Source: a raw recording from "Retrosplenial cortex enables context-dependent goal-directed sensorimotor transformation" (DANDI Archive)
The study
Thirsty head-fixed mice lick for water within 1 s of a 3 ms whisker deflection, rewarded in only one of two background noises; licking after a 10 ms tone is always rewarded. The authors image cortical activity and aim a blue laser at one site per trial, to excite inhibitory neurons in VGAT-ChR2 mice (line inferred here).

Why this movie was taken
One of many task sessions, not chosen for its content. Awake mouse PB188, left dorsal cortex through the skull, widefield jRGECO1a dF/F: brighter means more population calcium, but blood volume also alters brightness (uncorrected). Black -3.4%, white +8.8%; single cells unresolved. Anterior right, lateral up, midline at bottom; top right is outside the brain. Four 5 s trials in pink noise (whisker rewarded) are joined, so the picture jumps at 5, 10 and 15 s. Frames are 0.1 s (five averaged); pixels 27.8 µm. Events: 1.0 s whisker, lick ~1.5 s, water; 6.0 s tone, lick ~6.6 s, water; 11.0 and 16.0 s no stimulus, no lick response. The laser lasts 1 s from each of these times: twice at a control site off the left edge, then at x 83%, y 74%, then x 27%, y 17%. A bright laser spot is an artefact. Other movements are not listed.

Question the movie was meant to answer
Where and when does cortical signal change around stimuli, licking and laser light?

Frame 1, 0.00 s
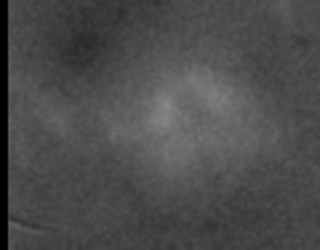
The left dorsal cortex of an awake, thirsty mouse is being filmed as a sheet of interacting areas. Posterior sensory areas receive whisker and sound input through the thalamus, and frontal motor areas help plan and drive licking. Its neurons carry jRGECO1a, which brightens when spiking and synaptic input raise calcium; each point sums many cell bodies and much neuropil, and blood volume also contributes. In other whisker-detection work, a deflection first activates the primary and secondary whisker sensory areas, then whisker and tongue/jaw motor areas, before licking recruits much of the dorsal cortex [PMC8285666]. Here the pink noise makes the whisker rewarded, so the same touch should be turned into a lick. The laser should drive GABAergic neurons that silence nearby excitatory cells, testing what each site contributes.

One second before the whisker stimulus, the cortex is at low but uneven ongoing activity. Most areas sit near baseline, while two patches, by approximate atlas position over face and tongue/jaw cortex, are raised by perhaps 2–3%. Small mouth or face movements, or spontaneous waves, could cause this, but movement is not listed. Auditory cortex lies about 1% below baseline, through less activity or more light-absorbing blood. A single frame cannot separate these.

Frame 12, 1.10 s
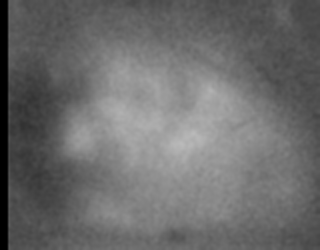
The whisker signal enters through barrel cortex first: in the frame containing the deflection, calcium rises by about 1.5% at the primary whisker area while mouth, frontal and medial cortex stay flat, the sharpest local rise there in the recording. By 1.10 s, still about 0.4 s before the listed lick, excitation has spread to forelimb, whisker motor, frontal and medial cortex. Such speed favours neuronal calcium over slower blood-volume changes, and the order fits touch passing from sensory to motor cortex, although arousal or early movement may join the later spread.

Before the stimulus, barrel cortex rose alone to about 5% at 0.50 s and auditory cortex to nearly 4% at 0.60–0.70 s, and both faded again, so the low auditory signal in the first note was transient. Unlisted whisking or spontaneous fluctuations could drive these.

Posterior cortex beside the laser's control site instead falls by 1–1.5% from its level at 0.90 s. Light spreading to its GABAergic neurons could suppress firing there, but a laser-related optical effect is also possible; similar falls occur at control-site light onset without a whisker stimulus in another mouse. Light seen by the mouse might contribute to the adjoining bright focus.

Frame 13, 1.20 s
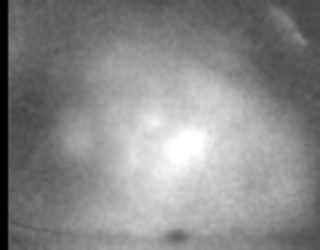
Cortical excitation has become strong and widespread by about 0.2 s after the whisker deflection, still some 0.3 s before the listed lick. Central, frontal and medial areas all rise within 0.1 s. A central patch, already slightly raised at 1.10 s, reaches the top of the display range (at least 8.8%), so its true peak is hidden. It lies far from the laser's control site, so it is unlikely to be the laser spot.

Its position suggests forelimb sensorimotor cortex rather than the main barrel field, though no area map is given. The mouse may therefore be starting a limb or body movement, with motor commands and sensory feedback adding to touch and arousal signals. A streak appearing outside the brain could also reflect movement, which may contaminate some brightness. This makes simple barrel-to-motor spread a less complete explanation.

The posterior margin near the laser stays comparatively low but is no longer falling, while its adjoining focus barely changes, so the surge is not uniform.

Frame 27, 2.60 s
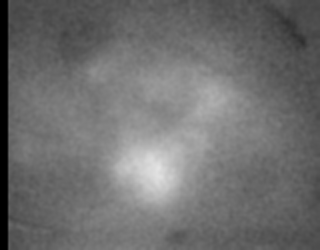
Around the lick, cortical excitation condenses from a broad surge into a few sensorimotor areas, then fades unevenly. By 1.30 s, about 0.2 s before the listed lick, a lateral focus beside the tongue/jaw sensory area reaches the display limit while the central activity extends posteromedially, where hindlimb or trunk cortex probably lies. The mouse may therefore be starting tongue and jaw movement within a whole-body action before the lick is registered.

Both areas remain at or near the limit to 1.70 s, when licking and water probably add touch feedback. Frontal and lateral signals then fall steeply by 2.10 s, but the posteromedial patch holds at 6–7% and swells again to nearly 8% at 2.50 s, perhaps through continued limb or postural activity. Ending excitation and calcium clearance probably drive the fall, while growing blood volume could deepen it.

Posterior cortex had already recovered to about 2.5% by 1.50 s with the control-site laser still on, then drops sharply at 2.00 s as the light ends before rising again by 2.30–2.40 s. That course does not look like inhibition held throughout the light and then released.

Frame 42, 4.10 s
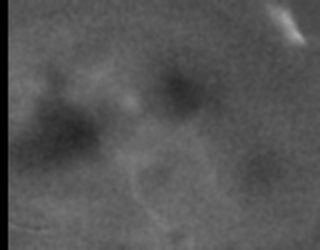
Cortex passes from residual sensorimotor excitation into patchy, shifting low-calcium states. At 2.80 s the posteromedial patch spreads laterally toward barrel cortex, perhaps through continuing limb or postural activity, then fades in steps from about 6% to 2.5% by 3.30 s. Posterior cortex, probably including visual areas, first dips below baseline at 3.20 s and falls to about −2% by 3.60 s, when a separate posteromedial zone, perhaps retrosplenial, also dims. That zone rebounds within 0.1 s, while the main trough persists and then shrinks by 4.10 s as new low patches appear in mouth-related sensory cortex and, more weakly, frontal cortex.

Such rapid, local falls and recoveries favour neuronal pauses, perhaps brief synchronized "down" states as arousal wanes after the reward. Blood volume could deepen them, and fine vessel outlines show that vascular or movement effects contaminate the signal. However, the posterior trough is not centred where excitation was strongest, so a simple delayed blood response fits poorly. Nor is it direct laser inhibition, since the laser stopped at 2.0 s, though a delayed network effect cannot be excluded.

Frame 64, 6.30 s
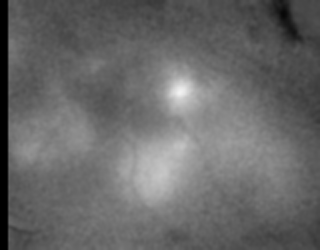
Before the cut at 5 s, face, mouth, forelimb and frontal cortex fall together into a low-calcium state from 4.20 s, deepest near −2.5% at 4.30 s, partly interrupted at 4.40 s and largely recovered by 4.80 s. This supports brief, large-scale pauses in firing, though blood volume may contribute.

The next trial opens with separate spontaneous activity: a face focus flashes at 5.30 s, a band running from face toward limb cortex is strong at 5.60 s and gone by 5.80 s, and a tongue/jaw focus of about 2% appears at 5.90 s.

The tone then reaches cortex. A small focus at auditory cortex rises by about 1% in the frame containing the tone and reaches about 2% at 6.10 s, together with a face focus; auditory changes of this size also occur spontaneously here, so the tone is a probable rather than certain cause. At 6.10 s, 0.5 s before the listed lick, forelimb and hindlimb or trunk cortex surges to 4–5%, and by 6.30 s a lateral mouth-area focus climbs past 7% with a weaker frontal rise. Sound is thus rapidly followed by what is probably action preparation or movement.

Posterior cortex also brightens from 6.10 s despite the control-site laser, weakening the earlier idea that spreading light suppresses it.

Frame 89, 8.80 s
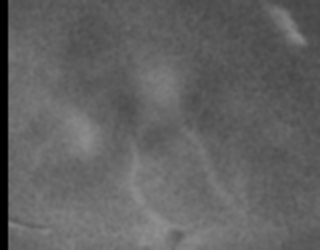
Around the tone-triggered lick, mouth and frontal cortex are driven strongly and briefly, while limb and trunk activity persists beneath them and outlasts them. The lateral mouth-area focus peaks near 8% at 6.50–6.70 s, spanning the listed lick, and joins a bright arc into frontal cortex, probably combining tongue and jaw commands with sensory feedback. By 7.10 s that arc has more than halved, and the posteromedial patch, active since before the lick, regains about 5.5% and dominates, as after the whisker-triggered lick, so touch and tone seem to converge on a similar action pattern.

The lateral arc revives moderately at 7.60–8.00 s, perhaps with further licking or swallowing, before fading by 8.80 s. Posterior cortex dims abruptly at 6.60 s, at the lick and midway through the laser, then climbs from about 7.10 s to 3% by 8.00 s. A fall that begins mid-pulse points to the action or network state rather than to direct light-driven inhibition.

Vessels converging toward the midline brighten from 7.60 s. Draining veins carrying better-oxygenated blood after the activity could explain this, but vessel narrowing or brain movement could too, so late signals are less purely neuronal.

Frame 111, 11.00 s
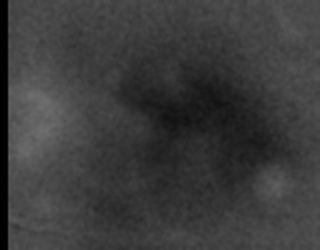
The cortex is generating fast, large spontaneous events with no listed stimulus, and it meets the third laser pulse in a low-calcium state. A face-area focus flashes at 9.00 s and another, near anterior barrel and face cortex, at 9.40–9.60 s. By 9.90 s that patch has fallen to about baseline while an anterolateral band into frontal cortex, already raised at 9.50 s, strengthens to about 4%; the two overlap, so either successive recruitment or a band that simply outlasts the patch is possible. The band resembles the earlier lick arc, so unlisted licking or grooming may contribute.

After the cut at 10 s, activity shifts from tongue/jaw cortex at 10.30 s to barrel cortex at 10.50 s, then drops into a trough at 10.60 s. That trough lasts only about 0.1 s: face cortex bursts to about 6% at 10.70 s, stays high at 10.80 s, and collapses by 10.90 s. The low state then deepens to about 2% below baseline at 11.00 s, while posterior cortex stays slightly raised. Collective firing followed by adaptation and inhibition probably causes these reversals, which are too fast for blood alone.

The bright frontomedial spot at 11.00 s sits at the laser site and is light artefact. Because calcium had already collapsed at 10.90 s, the start of this trough is not evidence of inhibition by the laser.

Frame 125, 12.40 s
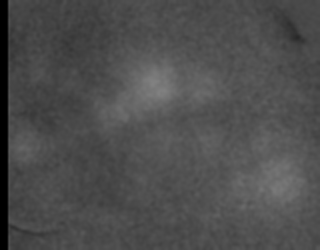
The frontomedial laser now coincides with a deep, sustained loss of sensorimotor activity, after a brief opposing response. Posterior cortex, probably including visual areas, jumps by about 3% within 0.1 s, at 11.10 s, and stays raised as it slowly declines; a tongue/jaw patch brightens at 11.20 s. In another session of this mouse posterior cortex also brightened within 0.1 s of no-stimulus pulses aimed at cortex, so this rise is probably light-linked: the mouse may be seeing the light, although an optical effect is possible.

By 11.50 s face, mouth and forelimb cortex fall to or near the display floor (-3.4%), and they stay low to 12.00 s except for one small focus. The laser ends at about 12.0 s; most of the trough has gone by 12.10–12.20 s, and a face-area patch rises above baseline at 12.40 s. This timing favours GABAergic silencing of frontal neurons that removes excitatory drive from connected areas, followed by rebound, and is too fast for blood alone. The earlier trough and a single trial leave a spontaneous pause possible.

The laser site still glows at 12.20–12.40 s, perhaps through rebound calcium or jRGECO1a photoswitching by blue light, known from other work [PMC13167472]. A streak outside the brain suggests movement, which may contribute to the late rise.

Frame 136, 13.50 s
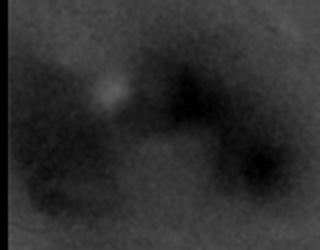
Well after the laser stopped at 12.0 s, sensorimotor cortex alternates rapidly between synchronized excitation and deep low-calcium states. A modest patch breaks into small foci by 12.60 s and regathers in face cortex by 12.80 s, before a trough spanning tongue/jaw to frontal cortex appears at 13.00 s. Just 0.1 s later the face patch surges to perhaps 6–7% and most of the trough fills. The patch collapses again by 13.20 s as forelimb and frontal troughs return, fires a second, smaller burst slightly more posteriorly at 13.30 s (about 4%), and by 13.50 s mouth and frontal cortex are at or near the display floor.

These reversals are too fast for blood alone and suggest collective firing and pausing, as in known slow rhythms of quiet or drowsy mice. Posterior cortex stays slightly raised from 13.00 to 13.30 s but joins the low state at 13.50 s, so areas couple only intermittently.

Comparable troughs without light weaken the earlier attribution of the 11.50 s trough to laser silencing, although a lingering post-inhibitory rhythm remains possible. The frontomedial glow is gone by 13.00 s, so any photoactivation was brief.

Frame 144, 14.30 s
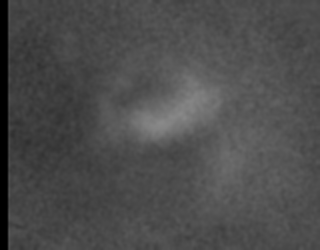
The sensorimotor network holds a long low-calcium state and then escapes it abruptly, still with no listed stimulus, lick or laser. Mouth-to-frontal cortex stays low from 13.50 to 14.00 s, its deepest part moving within the arc while the frontal end gradually recovers. Posterior cortex leaves the shared low state at 13.60 s, falls back to about −2.4% at 13.70 s and then fluctuates below baseline, so the areas remain only loosely coupled.

At 14.00 s a weak strip rises along the trough's medial edge. By 14.20 s most of the trough has filled and two patches are active, one inside the former trough; by 14.30 s they merge into a band at perhaps 3%, with a weaker frontal rise. Recurrent excitation, perhaps with thalamic input, probably restarts firing there.

The half-second trough could include blood volume, but its ending is too fast for blood alone. A streak outside the brain accompanies the trough and disappears by 14.20 s, so movement may contribute, making my quiet-or-drowsy reading less secure.

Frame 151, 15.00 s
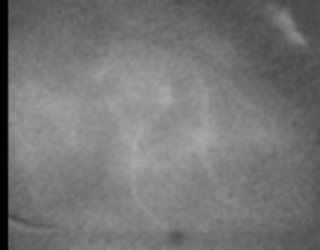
Sensorimotor cortex turns its weak restart into a large spontaneous burst, then returns to about baseline. By 14.40 s the band has spread laterally into the last pocket of the former trough. Calcium climbs to roughly 6–7% by 14.50–14.60 s as the strongest zone moves anteriorly from face toward tongue/jaw cortex, while posterior cortex stays at or below baseline. Recurrent excitation probably recruits neighbouring areas, then adaptation and inhibition end the burst: by 14.80 s only small foci remain, and by 14.90 s mouth and frontal cortex lie slightly below baseline, much shallower than the preceding trough. No streak outside the brain accompanies the burst, so gross movement is a less likely source, favouring the slow-rhythm reading again.

After the cut at 15 s, the next trial opens with a different state: nearly all cortex, including posterior areas, is raised by perhaps 2–4%. Arousal or locomotion could produce this, but the sharp vessel outlines and a bright streak outside the brain mean movement and blood volume probably contribute. No stimulus or laser has yet occurred in this trial.

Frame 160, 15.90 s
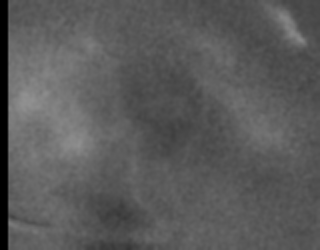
Sensorimotor cortex fires another spontaneous burst on top of the raised starting state and then falls quiet, with no stimulus listed. A focus in face sensory cortex, beside the anterior barrel field, grows to perhaps 6% by 15.30 s and is still strong at 15.40 s. By 15.60 s it has collapsed, flickering up once more at 15.70 s. An anterolateral band reaching toward frontal cortex, already raised with the rest of cortex, simply holds near 4% throughout and so stands out once the focus has gone, before fading by 15.90 s. The band therefore outlasts the burst rather than clearly receiving it. Local adaptation and inhibition could end the focal burst; unlisted licking or grooming could sustain the band.

Face and forelimb calcium end only near baseline, shallower than the previous trial's troughs. A posteromedial zone, perhaps retrosplenial, dips from 15.70–15.80 s, while posterior patches, probably visual, stay modestly raised.

The streak outside the brain stays steady throughout, so a fixed shift in position cannot explain these changes. The fourth laser pulse will therefore meet a cortex already falling quiet, so existing troughs cannot be credited to it.

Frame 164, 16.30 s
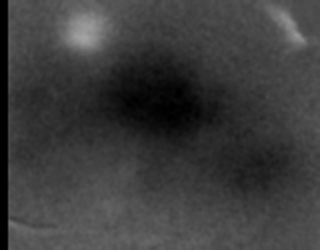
Sensorimotor cortex drops from near baseline into a deep low-calcium state as the fourth laser pulse, now at the approximate auditory position near the whisker sensory areas, begins with no listed stimulus. At 16.00 s, while the laser artefact is still faint, posterior cortex falls by about 3% and the posteromedial, perhaps retrosplenial, dip deepens sharply, but that dip fills by 16.10 s. Because it began before the light and ended while the light stayed on, a spontaneous pause fits better than laser silencing.

A trough through barrel, face and forelimb cortex instead persists, nearing the display floor by 16.30 s, while a separate frontal trough appears at 16.10 s, weakens, then returns. The laser's GABAergic neurons may be inhibiting or removing drive to nearby and connected areas, but this shutdown follows a burst and resembles earlier troughs without light. The artefact hides local inhibition.

Posteromedial and part of posterior cortex rebound at 16.10 s, at the same delay as the posterior rise in the third pulse, but only back to near baseline before posterior cortex sinks again. Any response to seeing the light is therefore masked or weak here. The steady streak outside the brain argues against a gross shift.

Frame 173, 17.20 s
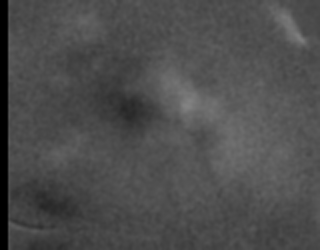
Sensorimotor cortex passes through the broadest low-calcium state of these notes during the fourth laser pulse, then restarts around its end. Barrel cortex, close to the laser site, stays at or near the display floor from 16.40 to 17.00 s, a hold not seen there elsewhere in this recording and suggestive of local or connected inhibition. Frontal cortex is not held: an anterolateral band activates at 16.40 s, drops out at 16.50 s and partly returns at 16.60–16.70 s. By 16.80 s face, frontal and much of posterior cortex join at or near the floor, with nearly half the cortex below −2.5%, sparing the lateral rim and a posteromedial patch.

Medial areas recover first, by 16.90 s, and by 17.00 s mainly barrel and face cortex remain at the floor. Because recovery starts before the laser's listed end, spontaneous collective pausing probably contributes to the widest phase. Most of the remaining trough fills by 17.20 s, when the band returns at perhaps 2%; this resembles the third pulse and fits restored excitatory drive or rebound. Such speed disfavours blood alone.

A new posteromedial dip, perhaps retrosplenial, shows that pauses continue locally. The laser site keeps only a faint glow, consistent with brief photoactivation or rebound.

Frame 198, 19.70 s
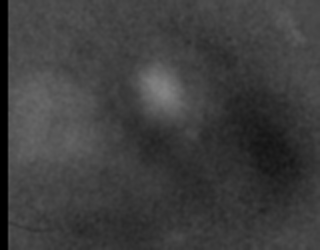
Sensorimotor cortex returns to repeated local bursts, with no listed stimulus or lick and the laser off since 17.0 s. The trough fills by 17.60 s and face cortex bursts to about 5% at 17.70–17.80 s. After a quieter moment at 18.00 s, face cortex and the anterolateral band rise together to about 5% at 18.30 s; the band then peaks near 6% at 18.60 s after the face focus has faded. By 18.90 s a face pocket has dropped out while the band stays active.

Around 19.20–19.30 s they swap: the pocket is active and a trough spans the band to frontal cortex. Face cortex then produces the largest burst of the no-stimulus trials, reaching the display limit at 19.50 s as its peak shifts anteriorly, while the band stays near or below baseline. By 19.70 s the patch has shrunk and the frontal trough deepens. Recurrent excitation followed by local adaptation and inhibition probably drives this; such rapid opposite changes fit poorly with blood alone. The streak outside the brain fades gradually, so posture or image position may be shifting, but that cannot easily explain the reversals.

Posterior, probably visual, cortex rises by 17.60 s, dips, then peaks near 3% at 19.30 s without the laser, so its brightening need not always mean the mouse saw the light.

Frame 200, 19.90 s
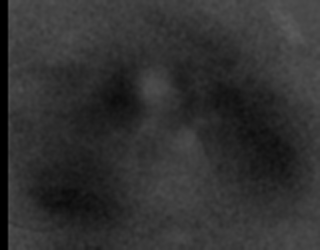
Dorsal cortex moves from local exchange into a wider low-calcium state at the end of a trial with no listed stimulus or lick. At 19.80 s the remnant of the face-area burst still holds between 2 and 3%, while a two-lobed focus appears on its anteromedial side, probably forelimb cortex, and a trough forms on its posterior side over barrel cortex, suggesting excitation recruiting neighbours as adaptation or inhibition follows behind.

By 19.90 s both foci have collapsed to near baseline. Posterior, probably visual, cortex loses its modest rise, and a posteromedial zone, perhaps retrosplenial, falls to roughly 2% below baseline; the frontal trough persists. Shared withdrawal of recurrent or thalamic drive could explain this, but such a drop within 0.1 s is quick even for jRGECO1a, so movement or optical effects may add to it. The streak outside the brain barely changes, arguing against an overall dimming.

The laser stopped 2.9 s earlier, so this pause again shows that single-trial troughs cannot establish silencing.

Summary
Dorsal cortex works as coupled sensory and motor areas whose population calcium rises with stimuli and action but also cycles spontaneously. At 0.00 s it showed weak activity in face and mouth cortex. The whisker deflection at 1.0 s raised barrel cortex first; forelimb, frontal and medial cortex followed by 1.10–1.20 s, before the lick at about 1.5 s. A lateral, probably mouth, focus joined by 1.30 s, and a posteromedial, probably trunk or hindlimb, patch outlasted both. Local low-calcium states followed (3.60–4.30 s). After the tone at 6.0 s, a small auditory focus was followed by limb cortex at 6.10 s and the lateral mouth focus by 6.30 s, which joined frontal cortex by 6.70 s; the posteromedial patch again dominated by 7.10 s, probably reflecting a shared licking and body-movement programme. In both trials without stimulus or lick, bursts, mostly in face and mouth cortex (10.70, 13.10, 14.60, 15.30, 19.50 s), alternated with troughs (11.50, 13.50, 16.80, 19.90 s), probably through recurrent excitation, adaptation and inhibition. Blood volume and movement probably added slower or artefactual changes.

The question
The movie answers it partly. It shows barrel cortex leading after the whisker and, less certainly because similar spontaneous changes occur, auditory cortex leading after the tone; broad sensorimotor rises follow within 0.1–0.2 s and precede licking, with lateral-frontal and posteromedial activity around it (1.30–1.70, 6.50–7.10 s). Movement preparation and movement cannot be separated. Face, mouth and forelimb cortex stayed low during the frontomedial laser and recovered at its end (11.40–12.10 s), but the trough began just before light and one of similar extent occurred without it (13.50 s). During the posterolateral laser, barrel cortex stayed near the display floor from 16.40 to 17.00 s and nearly half the cortex was low at 16.80 s, unmatched elsewhere here; yet other areas fluctuated and recovery began before light ended. Large troughs also occur in a laser-free recording of this mouse. Laser silencing is therefore suggested but not established. Posterior cortex changed within 0.1 s of some pulses, falling at 1.0–1.1 s and rising at 11.10 s; whether this is vision, inhibition or optics is unresolved.

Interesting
1. An anterolateral-frontal band stayed active after face-area bursts collapsed three times (9.90, 15.60, 18.60 s) without listed stimuli, but not after the burst at 19.50 s. This could be partial coupling between face and mouth or premotor areas, or unlisted movement. Confidence is moderate in the pattern, low in its cause. Faster imaging with face and limb video, across many trials, could test it.

2. Troughs were patchy: posterior cortex sometimes stayed raised while sensorimotor cortex fell (13.00 s), and a posteromedial, perhaps retrosplenial, zone dipped separately (15.90, 17.20 s). Local pauses within an awake cortex could explain this. Confidence is moderate that areas uncouple, low that firing stops. Multisite electrodes, pupil tracking and blood-corrected imaging would help.

3. The posteromedial patch persisted to 2.60 s and beyond after the whisker-triggered lick and dominated again after the tone-triggered one (7.10 s). Posture or hindlimb movement during drinking could sustain it. Confidence is moderate in the pattern, low in the cause. Paw-force or body video, area mapping and unexpected-water trials could separate movement from reward.

